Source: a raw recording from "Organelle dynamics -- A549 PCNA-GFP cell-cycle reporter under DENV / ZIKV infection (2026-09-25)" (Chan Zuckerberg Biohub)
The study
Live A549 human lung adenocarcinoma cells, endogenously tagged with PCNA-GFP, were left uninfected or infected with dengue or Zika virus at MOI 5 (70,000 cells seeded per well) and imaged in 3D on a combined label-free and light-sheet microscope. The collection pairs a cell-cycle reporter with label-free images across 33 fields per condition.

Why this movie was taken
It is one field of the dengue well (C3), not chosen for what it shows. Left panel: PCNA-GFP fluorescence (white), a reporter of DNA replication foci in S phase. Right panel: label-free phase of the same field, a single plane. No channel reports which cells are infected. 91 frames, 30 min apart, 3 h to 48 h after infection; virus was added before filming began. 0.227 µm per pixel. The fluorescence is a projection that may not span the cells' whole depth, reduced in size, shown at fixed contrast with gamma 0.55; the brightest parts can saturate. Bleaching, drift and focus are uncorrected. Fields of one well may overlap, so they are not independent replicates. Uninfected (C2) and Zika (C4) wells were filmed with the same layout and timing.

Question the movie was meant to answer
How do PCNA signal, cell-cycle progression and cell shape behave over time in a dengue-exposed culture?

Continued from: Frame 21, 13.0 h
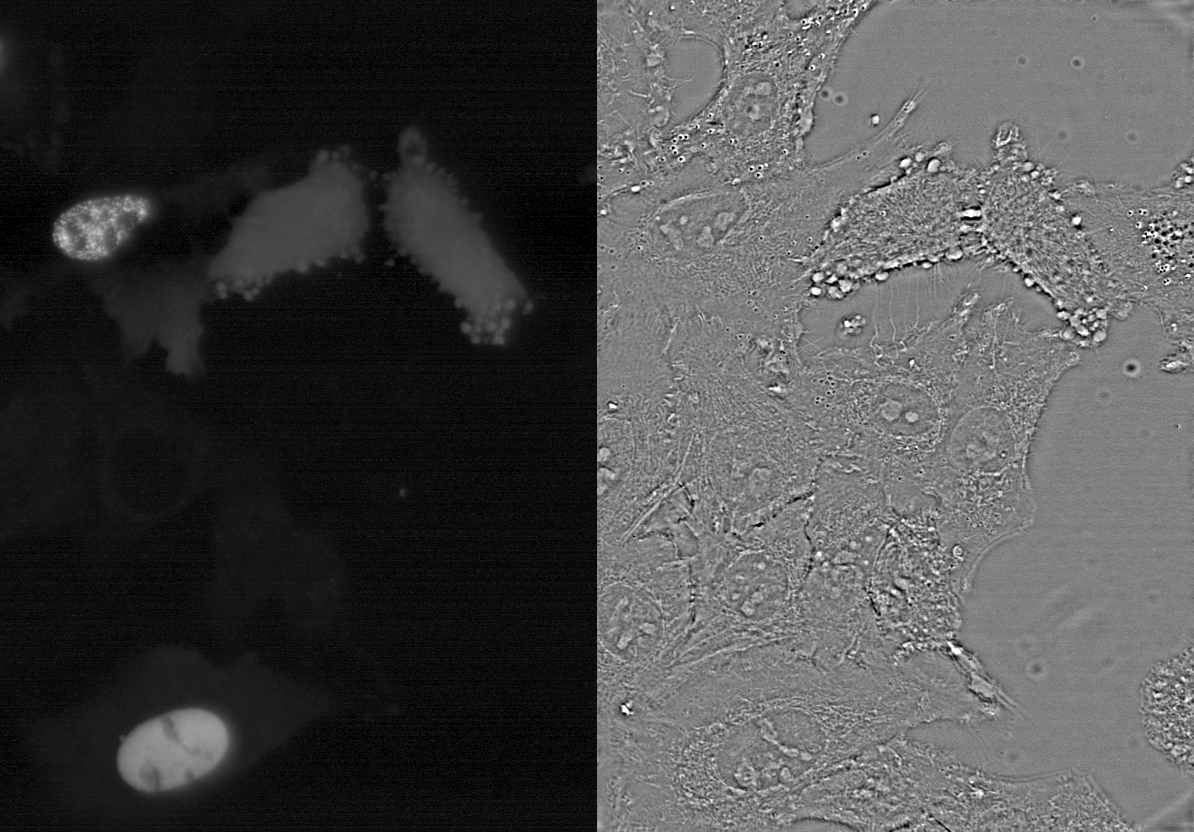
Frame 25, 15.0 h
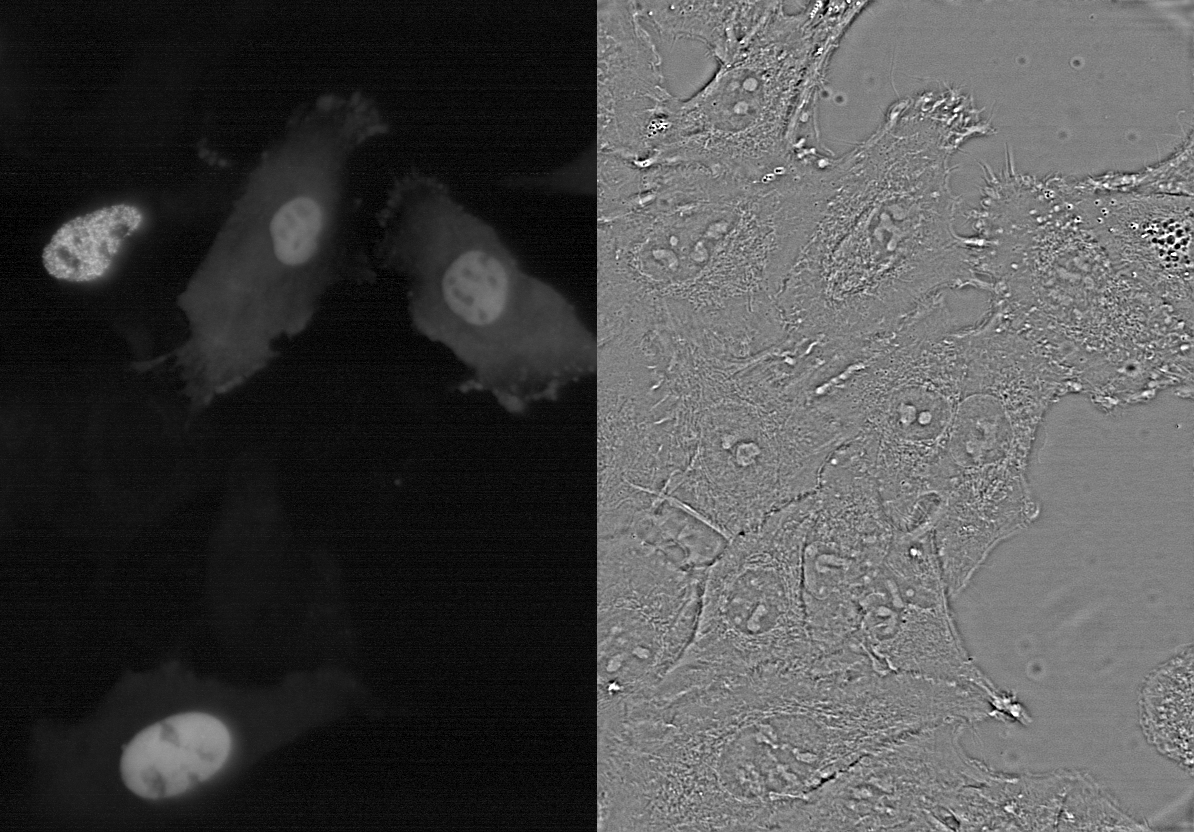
The central cell's two daughters exit mitosis and enter G1. By 13.5 h each has a small nucleus faintly enriched in PCNA, so envelopes have resealed and import has restarted. The nuclei then enlarge and brighten, with PCNA-free nucleoli becoming clear as nucleolar assembly proceeds. PCNA stays diffuse and without foci. Much remains in the cytoplasm at 15.0 h, supporting slow or incomplete re-import; uninfected daughters keep cytoplasmic PCNA for hours too, so this needs no viral cause.

Blebbing peaks across both daughters at 13.5 h. The daughter nearer the uppermost cell smooths by 14.5 h and its sister more slowly, as they respread and largely close the gap below. The neighbour's faint lamella disappears as the first daughter spreads there, possibly retracting on contact.

The uppermost cell remains in S phase 2.5 h after its first foci: they become denser and finer, so many early forks are probably still active. The lowest stays in G2, nucleoli intact, about 6.5 h after losing foci. That is well beyond the 1–2 h of the other two, but uninfected cells filmed in the same way took from about 2 to 7 h between losing foci and mitosis, so it is not yet clearly a delay.

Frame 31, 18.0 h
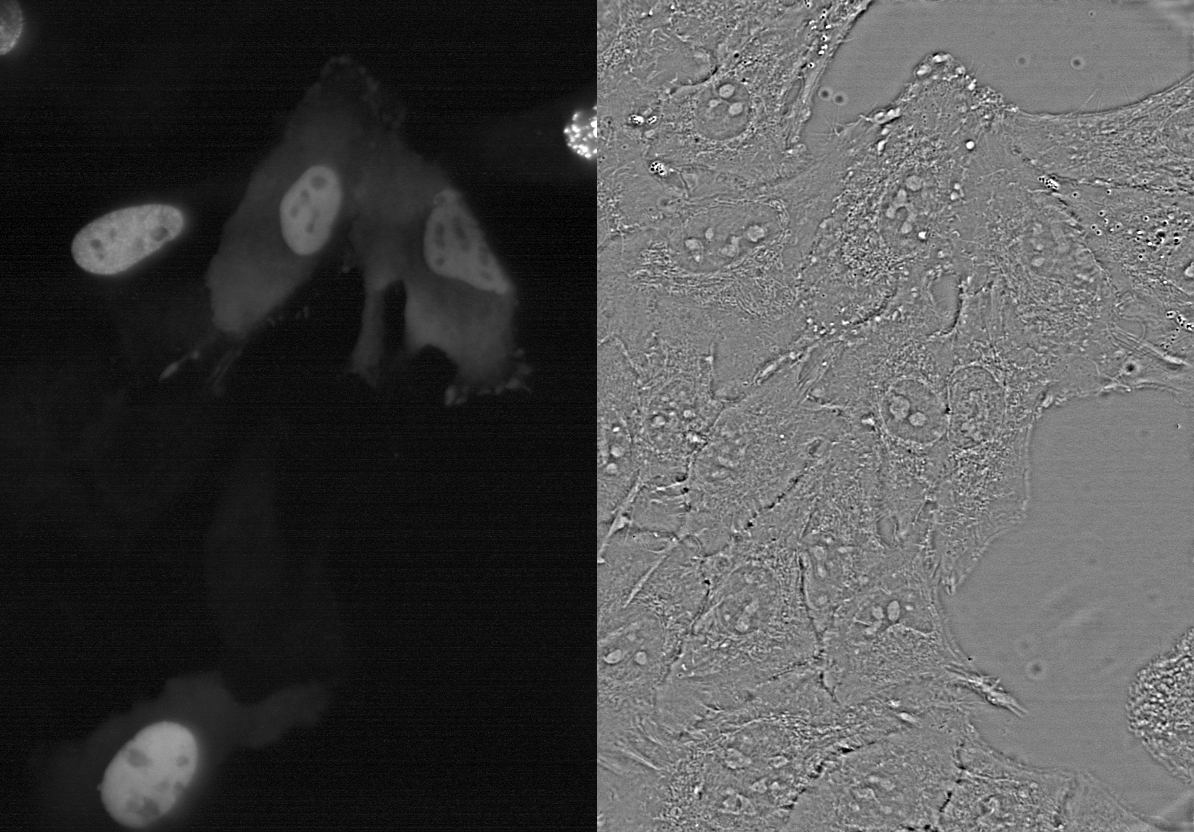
The uppermost cell's replication pattern fades. Its dense foci persist through 17.0 h, soften at 17.5 h and leave only fine mottling by 18.0 h, with PCNA-free nucleoli intact. Fork number has probably fallen, but no coarse late-S pattern was seen. The roughly 5 h since its first foci may therefore mean a short S phase ending in G2, or a lull between S-phase patterns; focus could also contribute.

The central cell's two daughters stay in G1, 5 h after furrowing, without foci. Their nuclei grow and their nucleoli sharpen, yet PCNA remains in the cytoplasm. They spread into contact again, and the daughter farther from the uppermost cell draws out tapering processes.

A PCNA-dark cell, still flat, condenses its chromatin by 16.5 h as expected of prophase, divides by 17.0 h with separated chromosome masses, and respreads by 17.5 h, so mitosis still runs quickly. At the sheet's margin, a tagged nucleus with large, bright foci moves into view, probably in mid-to-late S. The lowest cell has now spent about 9.5 h in apparent G2, longer than the 2–7 h of the uninfected cells I could follow, so delay or arrest is now likely, without revealing its cause.

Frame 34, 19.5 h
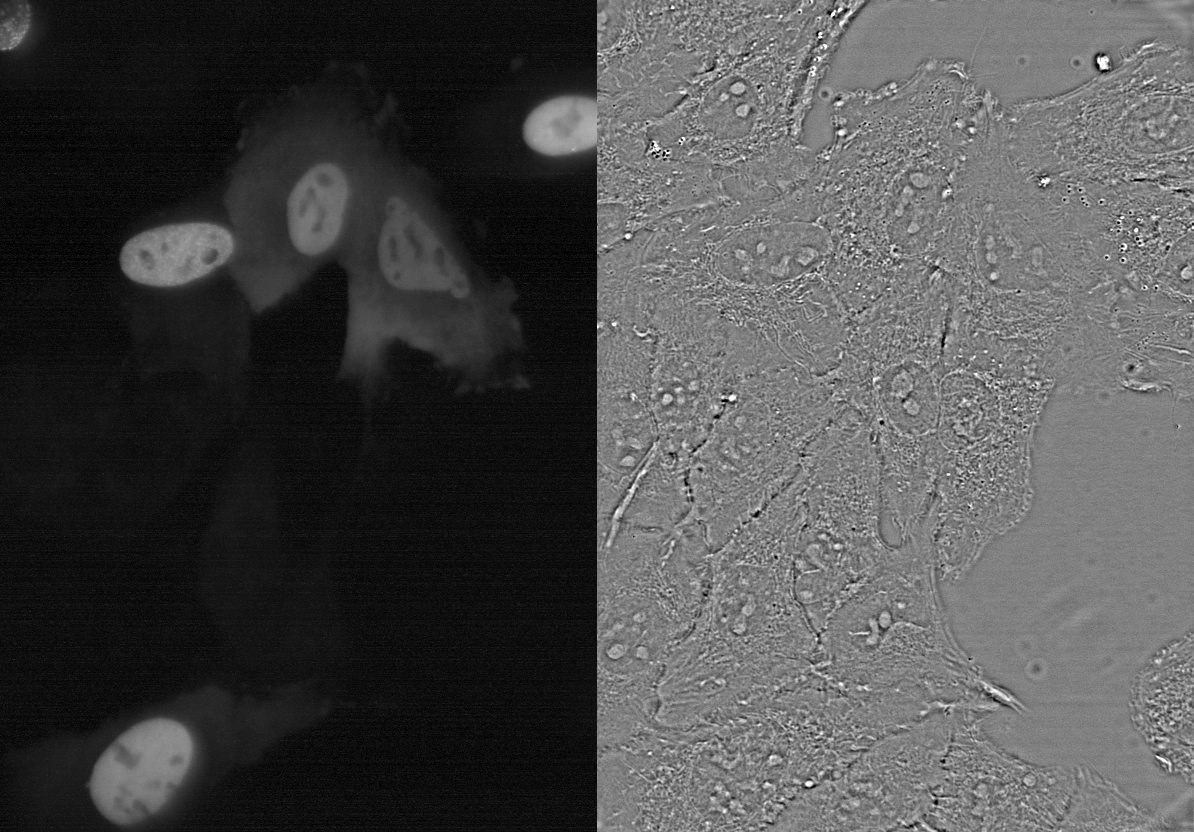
The tagged cell at the sheet's margin completes DNA replication. Its large, bright foci at 18.0 h give way within 30 min to diffuse PCNA with a few spots, and by 19.5 h the nucleus is smooth outside a nucleolus. This rapid unloading from the last forks means it was in late S and is now in G2.

The uppermost cell's mottling stays faint, no stronger than at 18.0 h and only slightly above the smooth texture it had in G1. Little of its clamp now sits in visible foci. Its nucleus is still enlarging, so slow replication with few resolvable forks remains possible, but so does a pause or an early exit to G2. Uninfected cells keep clear foci throughout S phase, so this near-loss of pattern is unusual.

The central cell's two daughters remain in G1 without foci, 6.5 h after furrowing. The nearer one retracts its trailing fibres and broadens toward the uppermost cell. In its sister, small rounded lobes become clear at both ends of the nucleus, perhaps envelope blebs or micronuclei left from mitosis; neither can be tied to infection. The lowest cell stays in apparent G2 at about 11 h, nucleoli intact.

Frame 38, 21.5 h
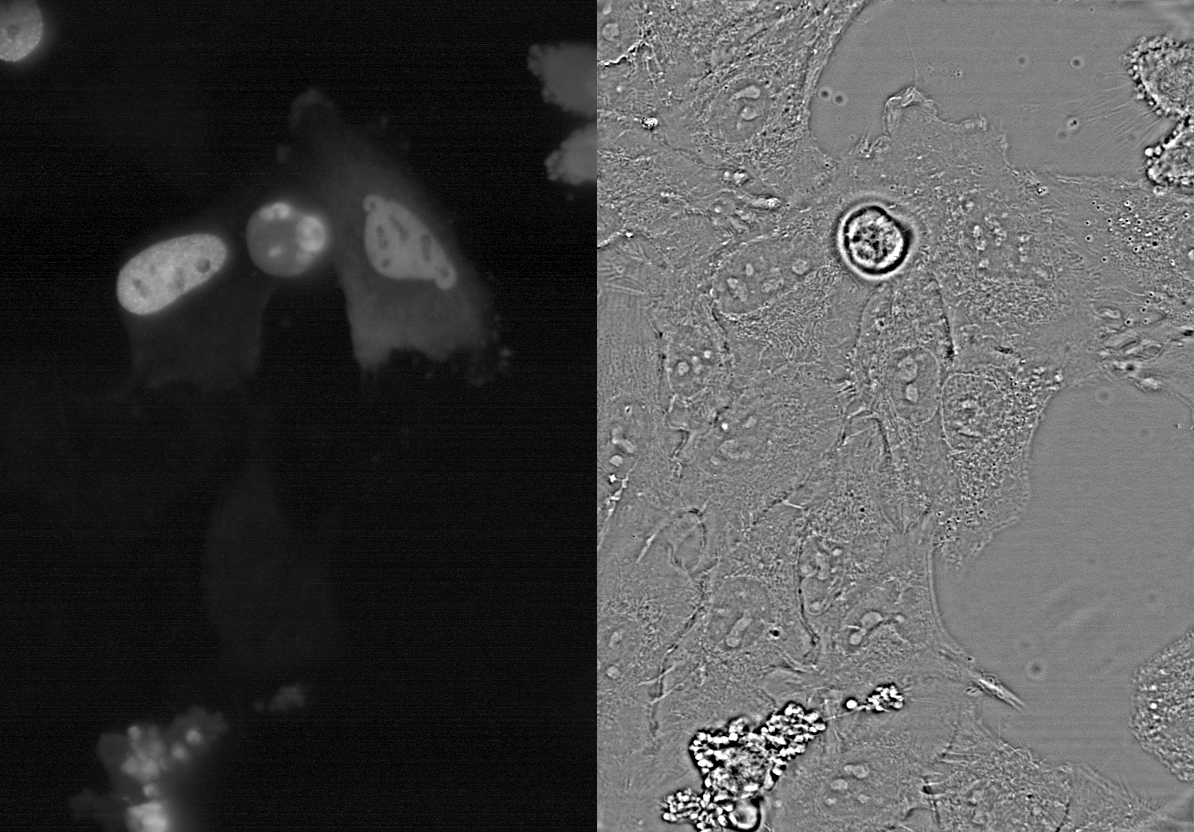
Two PCNA-tagged cells die within the same 30 min, with features of apoptosis. By 20.0 h the lowest cell, after about 11.5 h in apparent G2, retracts and blebs all over. Its nucleus shrinks and brightens, keeping PCNA concentrated rather than releasing it as in mitosis. It then breaks into PCNA-bearing fragments as the cell splits into bodies. The central cell's nearer daughter, in G1 without foci, collapses too: its nucleus fragments into bright globules and its body rounds up by 21.5 h. Caspase-driven dismantling is likely but unmeasured. Death from both G1 and G2 argues against a single cell-cycle trigger; dengue, light or other stress could contribute.

The marginal cell instead rounds by 21.0 h with PCNA spread throughout, then becomes two blebbing daughters by 21.5 h, about 2 h after clearing its last spots. The dying daughter's sister survives in G1 despite persistent nuclear lobes, and the uppermost cell keeps its fine mottling.

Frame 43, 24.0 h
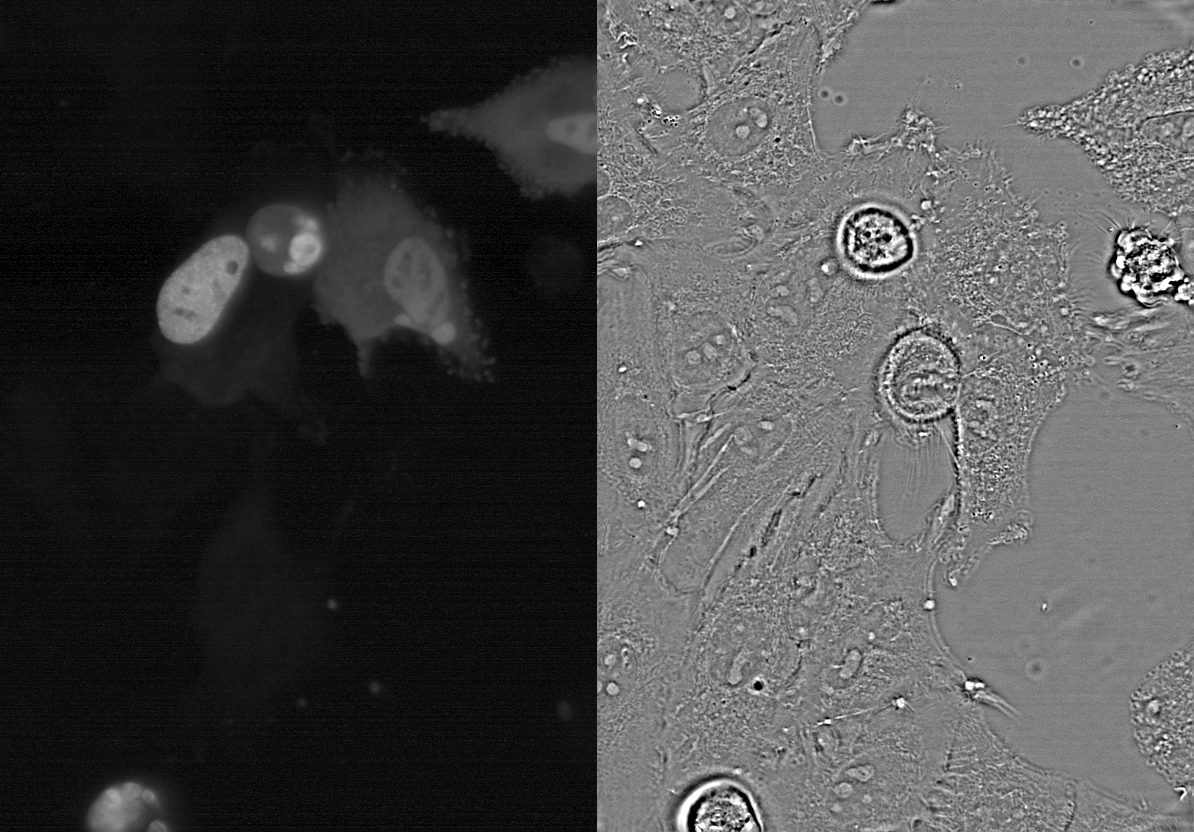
Nuclear organisation falters in the surviving sister. Its end lobe swells and by 23.5 h appears as rounded, PCNA-rich compartments, while the main nucleus dims toward the cytoplasmic level. Leakage or weak import through a damaged envelope would explain this, as could early apoptosis. Its margin beads and narrows, but it remains attached.

Both dying cells compact further. The lowest cell's scattered bodies draw together by 22.0 h into a mass that is smooth and round by 23.5 h, PCNA clumps retained. Near the sheet's margin, a vesicle-rich, PCNA-dark cell retracts and becomes a blebbing clump with no daughters visible; a third death is likely.

The cycle continues beside this. The visible marginal daughter respreads, rebuilds a PCNA-enriched nucleus by 22.5 h and extends a blebbing process. At the upper corner, a partly visible tagged nucleus loses its foci by 22.0 h, so it leaves S phase. Another PCNA-dark cell rounds on retraction fibres between 23.5 and 24.0 h, probably for mitosis. The uppermost cell keeps only faint mottling 11.5 h after its first foci. That time alone is not long, since uninfected cells spent about 13–17 h in S phase; what is odd is how little PCNA is in foci. Infection status remains unknown.

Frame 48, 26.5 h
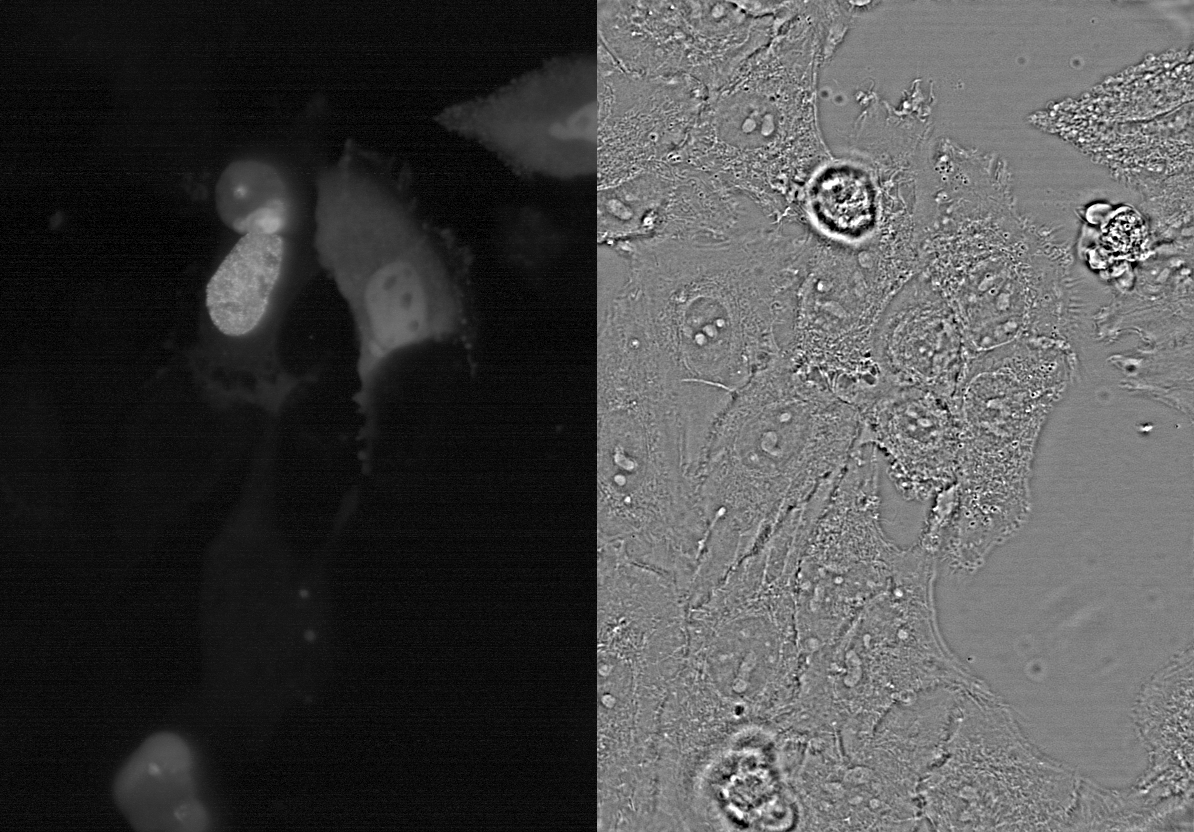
The uppermost cell probably loads more PCNA onto chromatin again. Its faint mottling sharpens into many fine puncta from 25.5 h, strongest at 26.0 h, about 13–14 h after the first foci. Resumed replication would explain this and is still within the 13–17 h S phases of uninfected cells; stalled forks or damage repair could look similar. By 26.5 h its nucleus is more compact and PCNA-free vesicles crowd its cytoplasm, matched by dense granules in phase; stress or the start of retraction is possible, but death is not yet evident.

The surviving sister's nucleus holds PCNA above the cytoplasm with clear nucleoli. Its end lobes shrink from view except for one small, PCNA-rich round body that stays beside the nucleus through 26.5 h, perhaps a micronucleus or pinched lobe. Recovery of the main nucleus weakens my suggestion of envelope failure or early apoptosis at 24.0 h. The cell also extends a long, beaded process.

The PCNA-dark rounded cell does divide: two lobes at 24.5 h become flattened daughters with nucleoli by 26.5 h. In the dead lowest cell, PCNA clumps fade by 25.5 h into a diffuse signal as the body swells or loosens, perhaps late breakdown of apoptotic chromatin.

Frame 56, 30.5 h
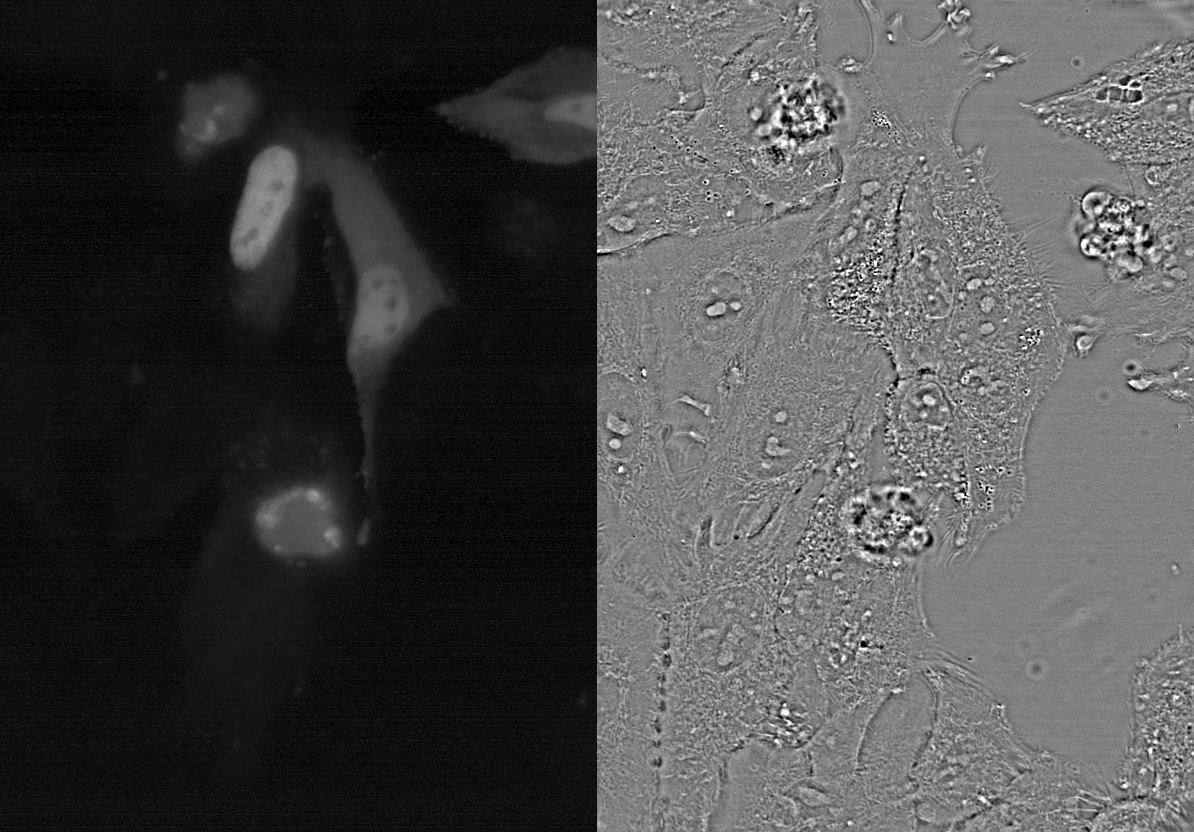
The uppermost cell loses its replication-like pattern. Its PCNA puncta look coarser at 27.0 h, thin out by 28.0 h and are gone by 28.5 h, leaving smooth nucleoplasm and sharp nucleoli, about 15.5–16 h after the first foci. Yet it never showed the bright, coarse foci with which the other tagged cells, and uninfected ones, finish S phase; PCNA granularity normally peaks just before G2 (PMC5464964). The clamp is therefore unloaded, but whether replication was completed is uncertain. Over 26.0–28.5 h the nucleus also loses about a third of its projected area as it elongates with the cell. No mitosis follows in about 2 h of apparent G2.

The surviving sister remains without foci 17.5 h after furrowing, far beyond the uppermost cell's 5–5.5 h G1. It narrows and lengthens its trailing process. At the lower border, a PCNA-dark cell is rounded on retraction fibres at 29.0 h and flat by 29.5 h, probably a mitosis.

Both dead tagged cells deteriorate further. The nearer daughter's smooth corpse becomes granular by 28.0 h. The lowest cell's corpse balloons with dilute PCNA at 28.0–29.0 h, shifts across the sheet, then loses the balloon by 30.0 h but keeps its clumps. Secondary necrosis, with membrane rupture, is likely.

